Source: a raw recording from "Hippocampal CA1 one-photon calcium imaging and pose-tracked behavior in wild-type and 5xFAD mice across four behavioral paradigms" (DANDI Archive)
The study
A shared dataset of one-photon miniscope calcium imaging from dorsal hippocampal CA1 in freely moving wild-type and 5xFAD mice, across three open-field paradigms and a contextual fear task, with tracked behaviour. It is meant for asking how CA1 cells represent place, movement, objects and context.

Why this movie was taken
It is one of many recordings, not chosen for what it shows. A male wild-type mouse, 8 months old, no drug listed, explores a 44 x 44 cm arena with four fixed objects, day 3 of 4. GCaMP6s (AAV, CAG promoter) brightens when calcium rises. Left: fluorescence. Right: local rise above each pixel's 30th percentile, diffuse background removed, black 0 to white +33.1%; field-wide changes show only on the left. The clip lasts 59.52 s (169 frames, about 0.35 s apart, each averaging 7 raw frames), starting 500 s into the session; 2.53 µm per pixel. Rigid motion correction only; bleaching is uncorrected, and compression leaves blocky texture. The animal is not shown. Scored behaviour: at object 3 0.5-1.2 s, object 4 23.4-25.1 s, object 2 55.2-56.0 s; rearing 39.2-40.4 s; mean speed mostly 0-5 cm/s, highest 2 s bin (9 cm/s) at 26-28 s.

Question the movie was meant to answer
Which CA1 cells change their calcium signal, when, and does this relate to the mouse's position, movement or object visits?

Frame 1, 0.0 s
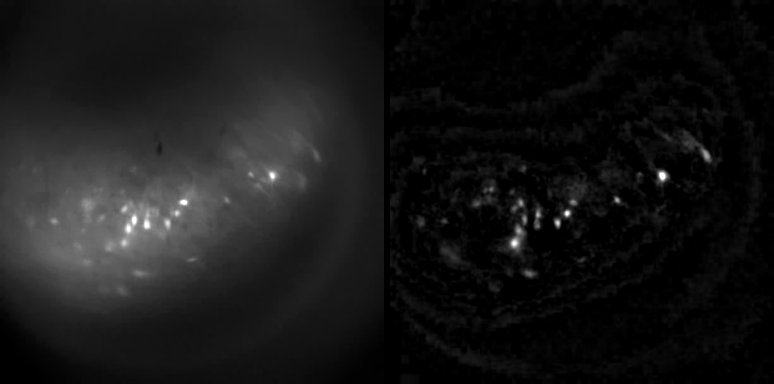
The tissue is the CA1 field of the dorsal hippocampus, where densely packed pyramidal neurons receive input from CA3 and entorhinal cortex, under the control of local interneurons. When a CA1 neuron fires, calcium enters through voltage-gated channels and GCaMP6s brightens. A burst gives a rise within a few hundred milliseconds and a decay over a second or more, so the signal follows recent firing, not single spikes. In other work, many CA1 pyramidal cells fire in restricted places, and some are modulated by speed or objects. This recording asks whether these cells do so as the mouse explores. The CAG promoter is not neuron-specific, so the compact bodies are probably mostly pyramidal somata, but interneurons or glia could be included.

At the start, a sparse subset is active: roughly a dozen cells stand above their own low level, most in a central cluster, with one strong cell and an elongated profile, perhaps a process or an obliquely viewed cell, toward the far end of the band. Some cells bright in raw fluorescence show little rise, which suggests high resting signal or strong expression rather than new firing. The mouse is scored at object 3 half a second later, but one frame cannot link these cells to it.

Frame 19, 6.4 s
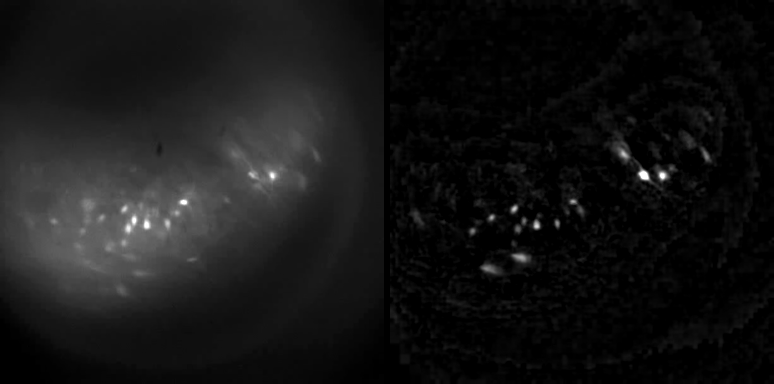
Active CA1 cells are turning over: a few stay elevated while others fire in sequence, as expected if each follows its own inputs. In the central cluster, the cell strongest at the start falls to about half by 2.5 s, while a neighbour rises from about 1 s, stays bright until nearly 6 s and is still partly raised at 6.4 s. In the gap between cluster and far end, another cell switches on at 3.5 s, peaks near 4.3 s and has decayed by 6 s.

At the far end, one cell lights up at 3.5 s, and by 3.9 s calcium fills a process of roughly 200 µm. It fades as the next cell brightens at 5.0–5.3 s, with processes on opposite sides of its soma. These are probably pyramidal neurons whose bursts raised calcium in soma and dendrites, though a bipolar interneuron is possible. Seeing dendrites lengthwise supports the earlier suggestion of an oblique view here. A further body beside the second cell begins to brighten at 6.4 s.

Two elongated profiles below the cluster also switch on, after 4.3 s and 5.0 s. The neighbour's rise overlaps the object 3 visit, but the faded cell was already bright before it, so one visit cannot establish object coding.

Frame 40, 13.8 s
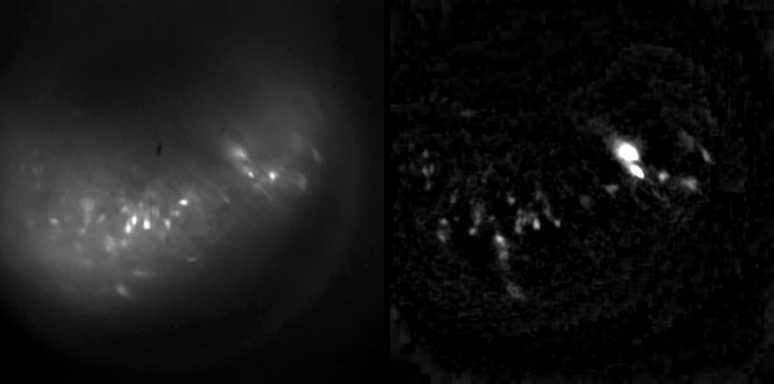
CA1 activity keeps passing from cell to cell, now recruiting neurons between the central cluster and the far end. The far-end body that began to brighten at 6.4 s flares at 6.7 s and fades over about 3 s. The elongated profiles below the cluster lose most of their signal by 8.5 s, a cell at the cluster's edge flares briefly at 8.9 s, and a near-end cell fills a short curved process at 9.2 s. At 10.6 s a body in the gap brightens, as does a thin spindle-shaped profile below it. At 11.3 s an adjoining, previously quiet cell fires strongly. By 12.8 s it is fading as a neighbour fires, with calcium filling a thin curved process, and that neighbour has nearly faded by 13.8 s. Two bodies at the lower edge of the cluster switch on together at 12.4–12.8 s.

The strongest event then comes at the far end, where an adjoining pair of bright bodies switches on at 13.5–13.8 s and shows in raw fluorescence, probably an intense burst. These may be two cells, or one soma with its proximal dendrite. The processes run roughly parallel, which favours aligned pyramidal dendrites over scattered interneurons.

No object visit or rear is scored here, so this turnover does not depend on either. Place coding could explain it, but the mouse's exact path is not available, so that remains a guess.

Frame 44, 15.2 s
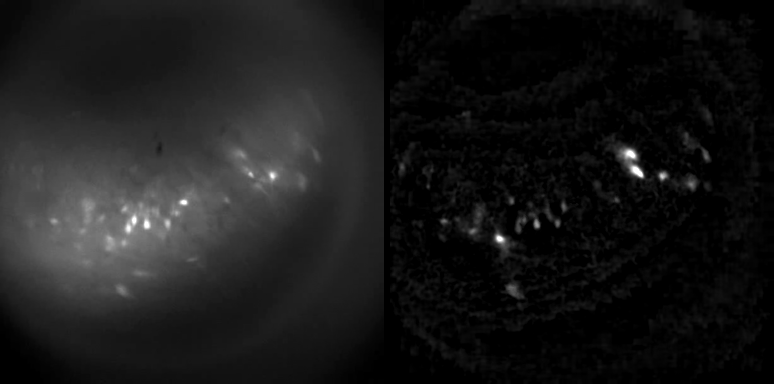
The strong burst at the far end decays as a cell at the lower edge of the central cluster becomes more active. In the far-end pair, the broad glow around the upper body shrinks over 1.4 s while the lower body holds its signal better, a decay consistent with GCaMP6s and calcium clearance after firing slows or pauses. In raw fluorescence the upper body falls to about 60% of its peak and the lower to about 70%. The unequal fading weakly favours two cells over one soma with its dendrite.

The cluster-edge cell climbs gradually into a compact bright soma, probably from continued firing rather than one burst. The body just below it, which had flared with it at 12.8 s, fades meanwhile to a diffuse streak. That body was at first the brighter of the two and the pair then diverged, so it is more likely a neighbouring neuron after a brief burst than a dendrite of the climbing cell.

Most cluster neurons stay at a low, steady level, so the change is cell-specific. No object visit or rear is scored, and a link to place remains untested.

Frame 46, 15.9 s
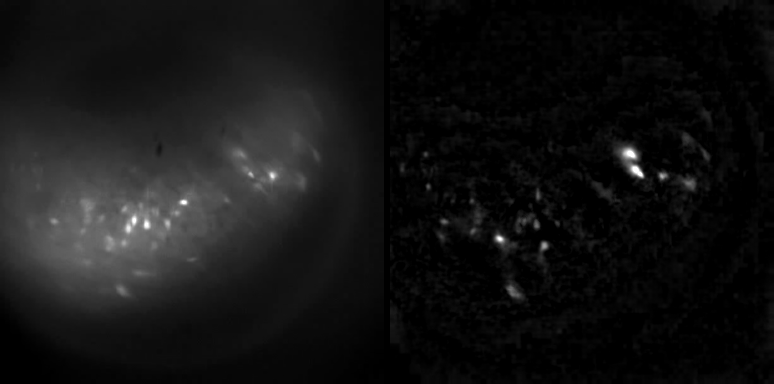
A new CA1 cell joins the activity just below the central cluster. It shows no clear rise at 15.6 s, then stands out as a compact soma at 15.9 s with a faint streak beneath it, probably its dendrite. An onset within one frame interval fits a brief burst, unlike the gradual climb of the cluster-edge cell nearby, which is now fading slightly, as if its firing has eased.

The far-end pair shrinks further at 15.6 s but broadens again at 15.9 s in both bodies. Renewed firing on top of slow GCaMP6s decay is the likelier cause. A small focus shift is less likely, because the bright soma beside the pair keeps the same raw fluorescence while the pair regains signal.

The whole raw field had brightened briefly around 15 s and now dims back, reaching beyond the labelled cells, so that change is probably optical or out-of-focus signal. No object visit or rear is scored here.

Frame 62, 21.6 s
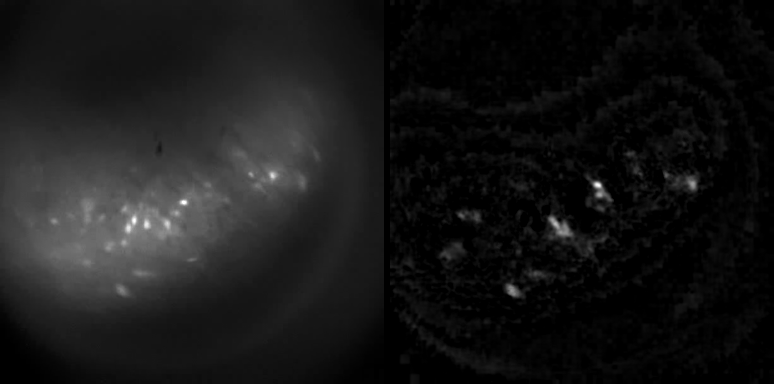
CA1 activity shifts from the far-end pair to neurons in the gap beside the central cluster. The pair brightens further to a peak near 16.5 s, with signal in an adjoining thin process by 17.0 s, confirming renewed firing. The lower body now exceeds its earlier peak while the upper does not, which again favours two cells. Both then decay over about 4 s, as expected when slow GCaMP6s reports a burst ending.

One gap cell peaks near 18 s while an elongated profile below the cluster flares at 17.4 s and mostly fades within about a second. A second gap cell peaks at 18.8 s, then by 19.8 s calcium fills a tight neighbouring group with processes running both ways. These may be several pyramidal neurons, or one soma with branching dendrites. The group's processes are gone by 21.6 s, but its brightest soma still holds more than half its peak, as a patch at the cluster's edge strengthens.

The lowest profile stays active throughout, so turnover is cell-specific. No object visit or rear is scored. The apparent march along the tissue need not be a travelling wave: in other work, neighbouring CA1 cells have place fields no more alike than those of distant cells [PMC12933062].

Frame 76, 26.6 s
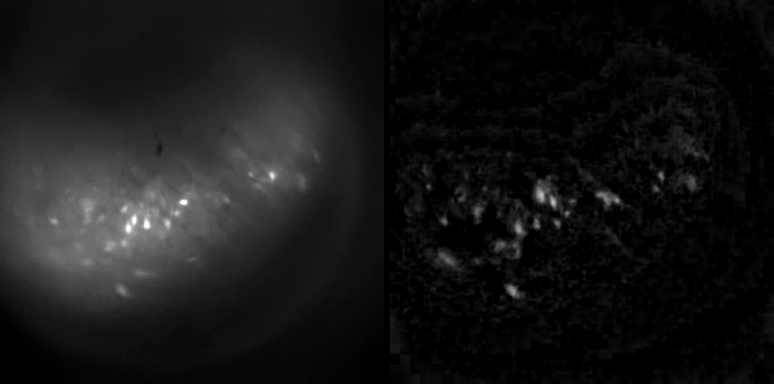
CA1 activity shifts from two strong bursts around the object 4 visit to a broader, weaker recruitment of the central cluster. Between 22.3 and 23.4 s a large elongated profile at the near end of the band flares, with calcium in a curved tail over 100 µm long, probably a dendrite, while the cluster-edge cell fires again. Both are already bright as the visit is first scored. Because GCaMP6s takes a few hundred milliseconds to rise, their firing probably began during the approach, so place coding fits as well as object coding. The tail falls to about half by 24.1 s and has mostly cleared by 24.8 s, ahead of the body, which fades over about 3 s, mostly during the visit, as expected when firing slows.

At 26.6 s many small cluster cells rise together, shortly after a gap cell fired at 25.5 s. This comes as the fastest 2 s bin begins, so speed-related drive is possible, but raw background also brightens, and out-of-focus signal or movement-related focus shift could contribute. The lowest profile holds fairly steady throughout, following neither event.

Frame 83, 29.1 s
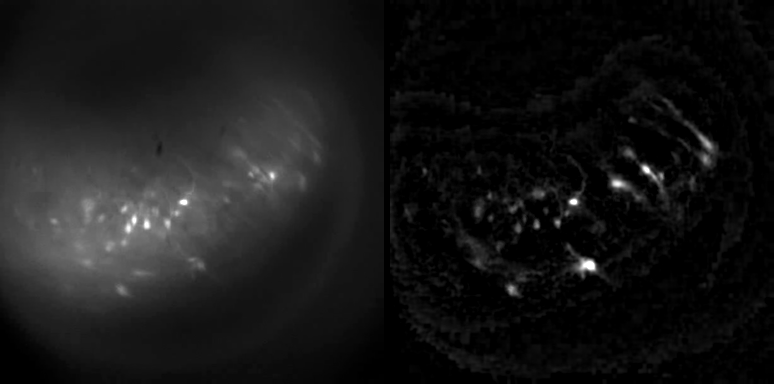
CA1 activity moves from the diffuse cluster recruitment to a few strong cells, then to a near-synchronous group in the gap and far end. The cell at the cluster's far-end edge climbs from 26.9 s and stays bright, with calcium in a thin curved process over 100 µm long, probably a dendrite. By 28.3 s a previously quiet cell below the band has fired intensely, with processes on opposite sides of its soma, and it holds its signal at 29.1 s.

Between 28.7 and 29.1 s at least two cells, one in the gap and one at the site of the far-end cell that fired at 5.3 s, brighten together with several long, roughly parallel far-end processes, though one process was already faintly raised. A focus shift is less likely, because the curved process and many cluster somata barely change. Shared input is plausible, perhaps a sharp-wave ripple, since the mouse now averages only 1 cm/s, but no field-potential recording tests this, and in other work CA1 cells also synchronise outside ripples [PMC12517686].

Raw background dims after the fastest bin while several small somata stay raised, so the earlier broad rise probably mixed real activity with diffuse signal.

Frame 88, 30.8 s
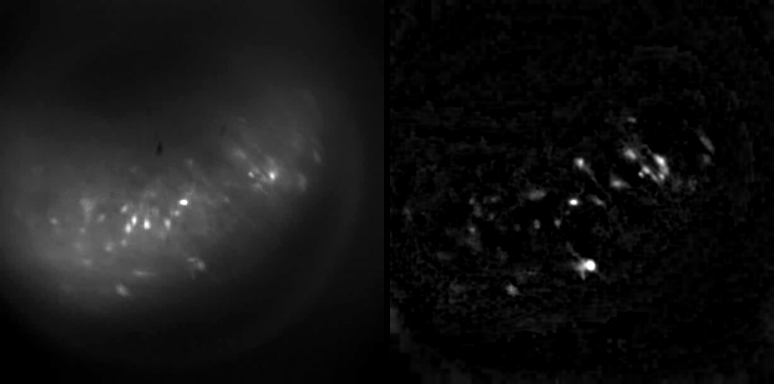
The near-synchronous group breaks up, and activity passes to other cells along the gap and far end. The long far-end processes fade from 29.4 s, while the two cells that rose with them hold or strengthen until 29.8 s, then decay. A sharp-wave ripple, typically about a tenth of a second, could have started the group, but these differences suggest that each cell's firing also followed its own inputs, though slow GCaMP6s blurs the comparison.

At 30.1 s a previously quiet cell between the cluster edge and the gap fires, with calcium in a thin process about 100 µm long by 30.5 s, probably a dendrite, and is already dimming at 30.8 s. Small far-end bodies light up at 30.1–30.5 s as the cell beside them fades. They lie roughly 150 µm from the tight group that fired at 19.8 s, so these are different neurons.

The cell below the band fires again, peaking at 29.8 s, and is clearly decaying by 30.8 s. The cluster-edge cell's curved process clears from its far end while its soma stays bright, as expected if thin dendrites shed calcium faster. No object visit or rear is scored.

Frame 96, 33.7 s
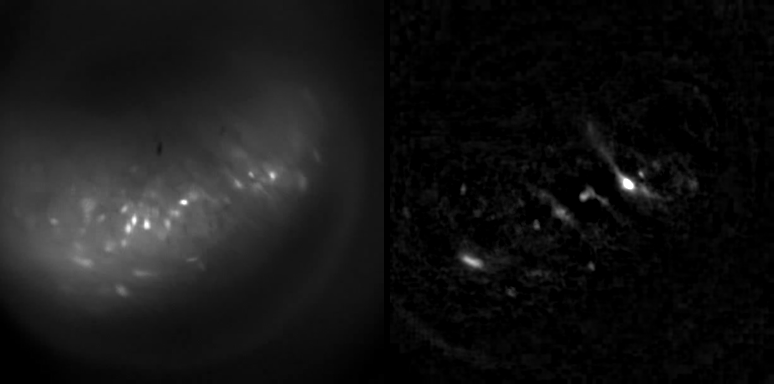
CA1 passes through a brief lull, then a new set of separated cells fires. From 30.8 to 32.6 s most gap cells and the cluster-edge cell fade almost to their low level, apart from one far-end cell that rises again at 31.5–31.9 s. The cell below the band loses its processes first and its soma more slowly, again consistent with thin dendrites clearing calcium faster.

At 32.9 s a gap cell fires strongly, and by 33.3 s calcium fills a process about 200 µm long and a shorter one on the opposite side of its soma, as in a pyramidal neuron with apical and basal dendrites. The long process is already dimming by 33.7 s while the soma holds. An elongated cell at the near end and a streak at the cluster's edge, both faintly raised at 32.6 s, strengthen in the same frame as the gap cell. Another gap cell with a thin curved process follows at 33.7 s.

Three sites far apart rising within about 0.35 s could share an input, or coincide by chance, while the later gap cell fits a separate one. No object visit or rear is scored, so place remains an untested explanation.

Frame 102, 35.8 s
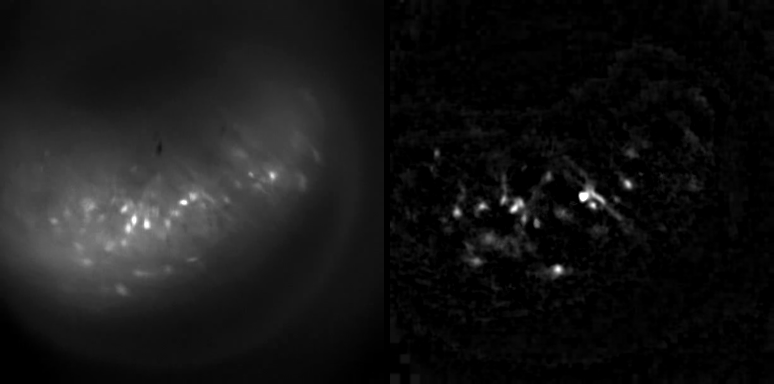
CA1 activity moves back into the central cluster and then to a strong burst in the gap. From 34.4 to 35.1 s several cluster cells switch on one after another and stay raised to 35.8 s, so their firing is probably sustained or repeated. The strong gap cell, near-end cell and cluster-edge streak fade meanwhile. These opposite changes and staggered onsets argue against a simple focus shift. The gap cell's long process again clears before its soma: by 34.4 s it is close to baseline while the soma keeps about 70% of its peak.

The gap cell with the curved process had dimmed only partly by 34.7 s when, at 35.4 s, it, or an overlapping neighbour, fires intensely, filling a process over 150 µm long with fainter branches on the opposite side. A small adjoining soma rose at 34.7 s, so local firing began before this burst. Below the band, a soma appears within one frame interval at 35.1 s and is dimming by 35.8 s, as after a brief burst.

No object visit or rear is scored here.

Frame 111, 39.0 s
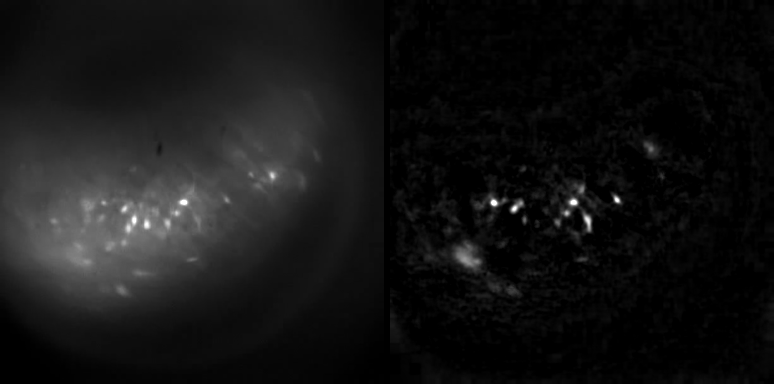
CA1 activity passes from the strong gap burst to its neighbours, then reaches a different set of cells just before a scored rear. The burst holds to 36.1 s, halves by 36.8 s and has largely decayed by 37.6 s, its processes clearing with it. By 37.2 s a cell about 20 µm away has fired, with thin processes on opposite sides of its soma, fitting a pyramidal neuron; it fades by 39.0 s. Two compact cells nearby strengthen by 37.6–38.3 s and stay raised. In the cluster, a cell with a process of roughly 100 µm flares at 36.1 s and clears by 37.6 s, while an adjacent pair stays active throughout.

At 38.6 s a cluster soma, an elongated gap cell and a broad near-end patch switch on within one frame and strengthen to 39.0 s, when a diffuse patch also shows at the far end. The near-end patch is probably out-of-focus neurons or neuropil. The rear is scored from 39.2 s, about 0.6 s after these onsets, so preparation for the rear or place could drive them, but movement could also shift focus; one event cannot establish rear coding.

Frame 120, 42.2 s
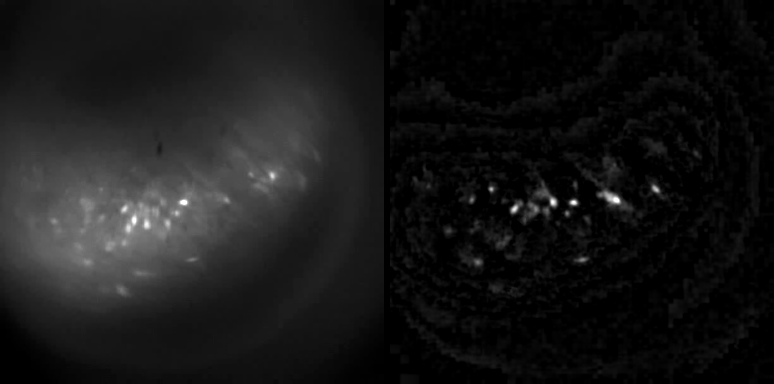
CA1 recruits separated neurons along the whole band in the second half of the rear, then passes activity to other cluster and gap cells. Far-end parallel processes brighten at 40.0 s. By 40.4 s, a near-end group and a cluster soma with a thin forked process have strengthened, and another cell between the cluster and gap fills a process about 200 µm long. These are probably bursts invading dendrites. Shared drive during or just after the rear is plausible, but several somata were already faintly raised, and movement could shift focus. Most of these processes fade by 41.1 s and are gone by 41.8 s, before the brighter somata.

A small elongated profile below the band starts to rise at 39.0 s, stands out by 39.7 s and, unlike these brief events, stays raised to 42.2 s, so its calcium is sustained. The broad near-end patch was present before the rear, peaks near 39.7 s and fades slowly, leaving a small soma by 42.2 s; it probably includes out-of-focus activity, so it is weak evidence for rear coding. From 41.8 s another cluster cell with a process switches on, and a gap cell strengthens as a far-end neighbour appears, so firing continues after the rear ends.

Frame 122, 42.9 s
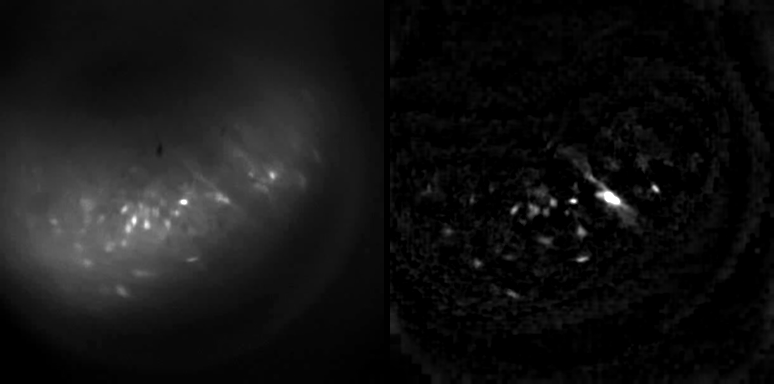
CA1 activity concentrates in one gap cell as the cluster quiets. That cell, which switched on at 41.8 s, climbs through 42.5 and 42.9 s until its soma clips at the top of the display range. Calcium fills a process of nearly 200 µm that broadens away from the soma, with a shorter, fainter extension on the opposite side. This fits a pyramidal neuron firing a prolonged or repeated burst that invades apical and basal dendrites, although a small lobe beside the soma could be a second cell.

The cluster cell that switched on at 41.8 s loses its process by 42.5 s while its soma dims more slowly, and two small cells nearby fade. A soma between the cluster and the gap appears at 42.5 s and strengthens. The bright cluster-edge cell dims slightly, whereas the elongated profile below strengthens slightly.

These opposite changes argue against a shared focus shift. The burst begins more than a second after the rear ended, with no object visit scored, so its cause remains open.

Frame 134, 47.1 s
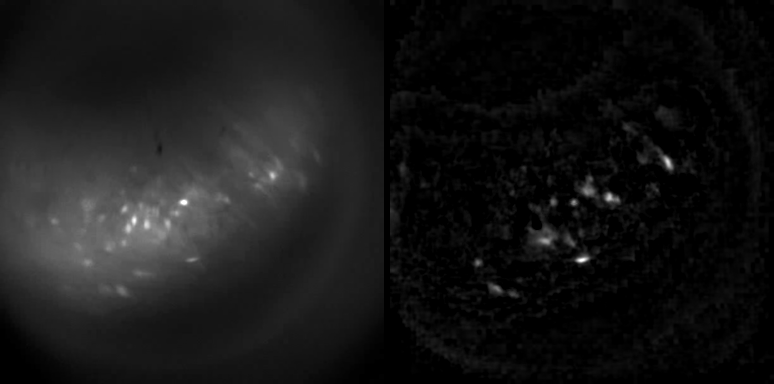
CA1 activity disperses from the single strong gap cell to its neighbours, the far end and the lower cluster. The gap cell's process has mostly cleared by 45.0 s, while its soma holds near its peak to about 44 s and then dims over about 3 s, the usual order after a dendrite-invading burst. As the soma dims, a lobe beside it remains, weakly favouring a second cell. A patch next to it switches on at 43.9 s and persists, so it is probably a neighbouring neuron or group, not the clearing dendrite.

At 46.1 s a far-end soma, faint one frame earlier, becomes bright with a process of roughly 150 µm, and a lower-cluster soma fires in the same frame. The far-end process dims faster than its soma from 46.4 s. A compact far-end cell dims, recovers at 45.0–45.7 s and fades again, suggesting repeated firing. In the lower cluster, a broad patch seen at 42.9–44.6 s returns at 46.8–47.1 s, possibly out-of-focus neurons.

The elongated profile below stays active throughout and slowly strengthens. No object visit or rear is scored, so this turnover needs neither.

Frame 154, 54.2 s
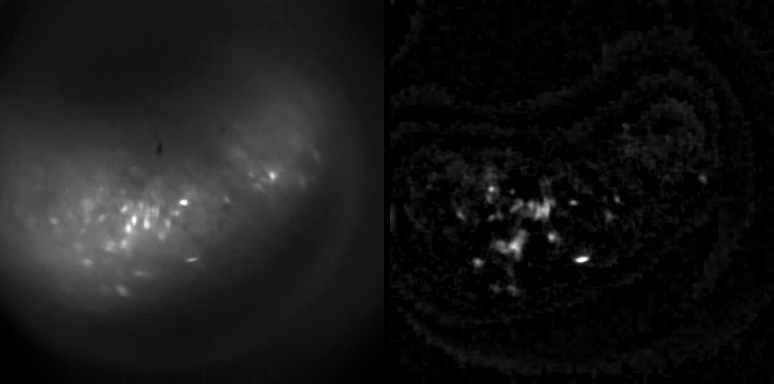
CA1 activity stays in the gap first, then moves into a broad recruitment of the central cluster about a second before the object 2 visit. By 48.2 s a gap cell roughly 30–40 µm from the one bright at 47.1 s has fired strongly, with short faint processes; by 49.6 s only a compact soma remains, as after a burst. A tight gap group with a thin process follows at 50.0–50.3 s and nearly fades by 53.1 s, when small near-end and cluster cells stand out. One lower-edge cluster soma then fires strongly at 53.5 s and is fading by 54.2 s.

At 53.9–54.2 s several patches of cluster cells rise together, including the lower-cluster cell that was strongest at the start of the clip and had been silent for about 15 s. The mouse speeds up and enters the centre zone at 54.3 s, where it also was at the start, so place or movement could recruit these cells as well as an approach to the object. In other work CA1 cells respond to centre location and mobility, many before centre entry [PMC9744181]. Raw fluorescence brightens across the cluster too, so out-of-focus activity or a focus shift may contribute.

The broad lower-cluster patch fades after 47.1 s and returns briefly at 51.7 s, but it is silent by 54.2 s and takes no part in this rise. The elongated profile below peaks near 53 s and stays bright, suggesting sustained firing or persistently raised calcium independent of these shifts.

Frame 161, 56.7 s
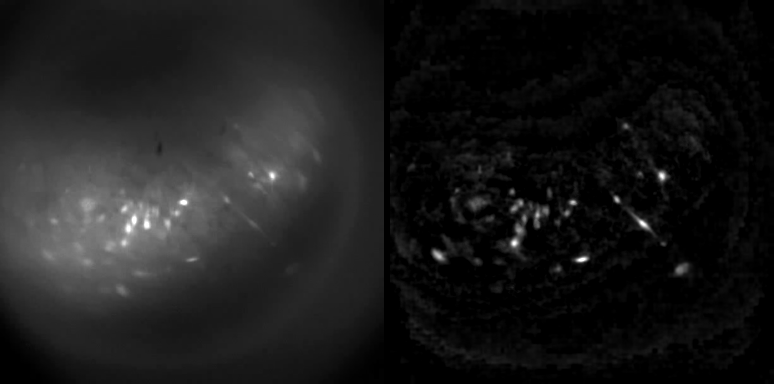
CA1 cluster recruitment dips slightly and then surges during the object 2 visit, as a few distinct neurons outside the cluster also fire. Active area in the cluster falls by about a third from 54.2 to 55.3 s, then nearly doubles at 55.6 s, when the lower-cluster soma and at least four neighbours jump within one frame, and has declined by more than half at 56.7 s. At 55.3 s a soma below the cluster flares, then decays over about 1.4 s, as after a brief burst. A spindle-shaped cell below the gap fires with it, filling thin straight processes that span nearly 200 µm; it dims at 56.3 s and brightens again at 56.7 s. Nearby cells change smoothly, so this suggests renewed firing rather than a focus shift.

A far-end soma brightens steadily, and a diffuse body outside the band rises at 55.6 s, probably out of focus. A near-end cell follows at 56.3 s, after the visit ends.

These onsets fit object-, place- or movement-related firing, because the mouse is in the centre zone throughout and moving faster than usual. The soma below the cluster and the spindle also fired at 35.1 and 10.6 s, and the diffuse body at about 50 s, with no visit scored, so none is specific to object 2. The elongated profile below stays bright and declines slowly, with no step at the visit.

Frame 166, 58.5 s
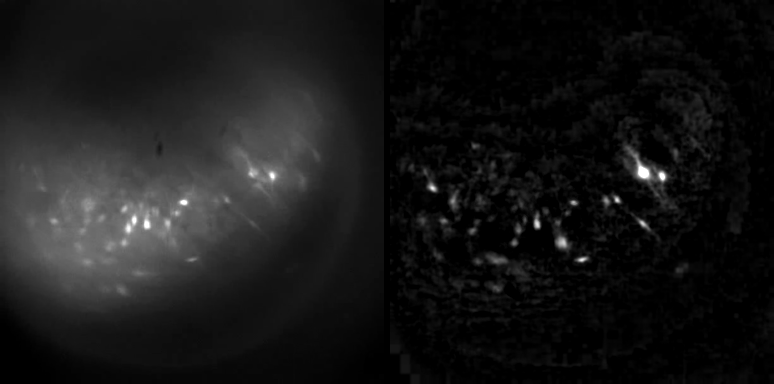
CA1 activity continues to turn over after the object 2 visit, ending in an intense burst at the far end. Beside the steadily bright far-end soma, a weak patch strengthens slightly by 58.1 s. One frame later, its soma clips at the top of the display range and calcium fills processes of about 100 µm on opposite sides. The burst also shows in raw fluorescence, and the unchanged neighbour argues against a focus shift. Firing strong enough to invade the dendrites of a pyramidal neuron is likely.

The spindle cell and its thin processes dim to 57.4 s, recover together at 57.7 s and weaken again by 58.5 s, supporting repeated firing. A spindle-shaped soma with processes on both sides could be a bipolar interneuron, though a pyramidal neuron seen lengthwise is possible.

A soma below the cluster rises from 58.1 s, as does a near-end cell with a short process, while the lower-cluster soma and earlier near-end cell fade. These onsets come about 2 s after the visit and just after the mouse leaves the centre zone for the wall at 57.5 s, so direct object-driven firing is less likely, though place coding remains possible.

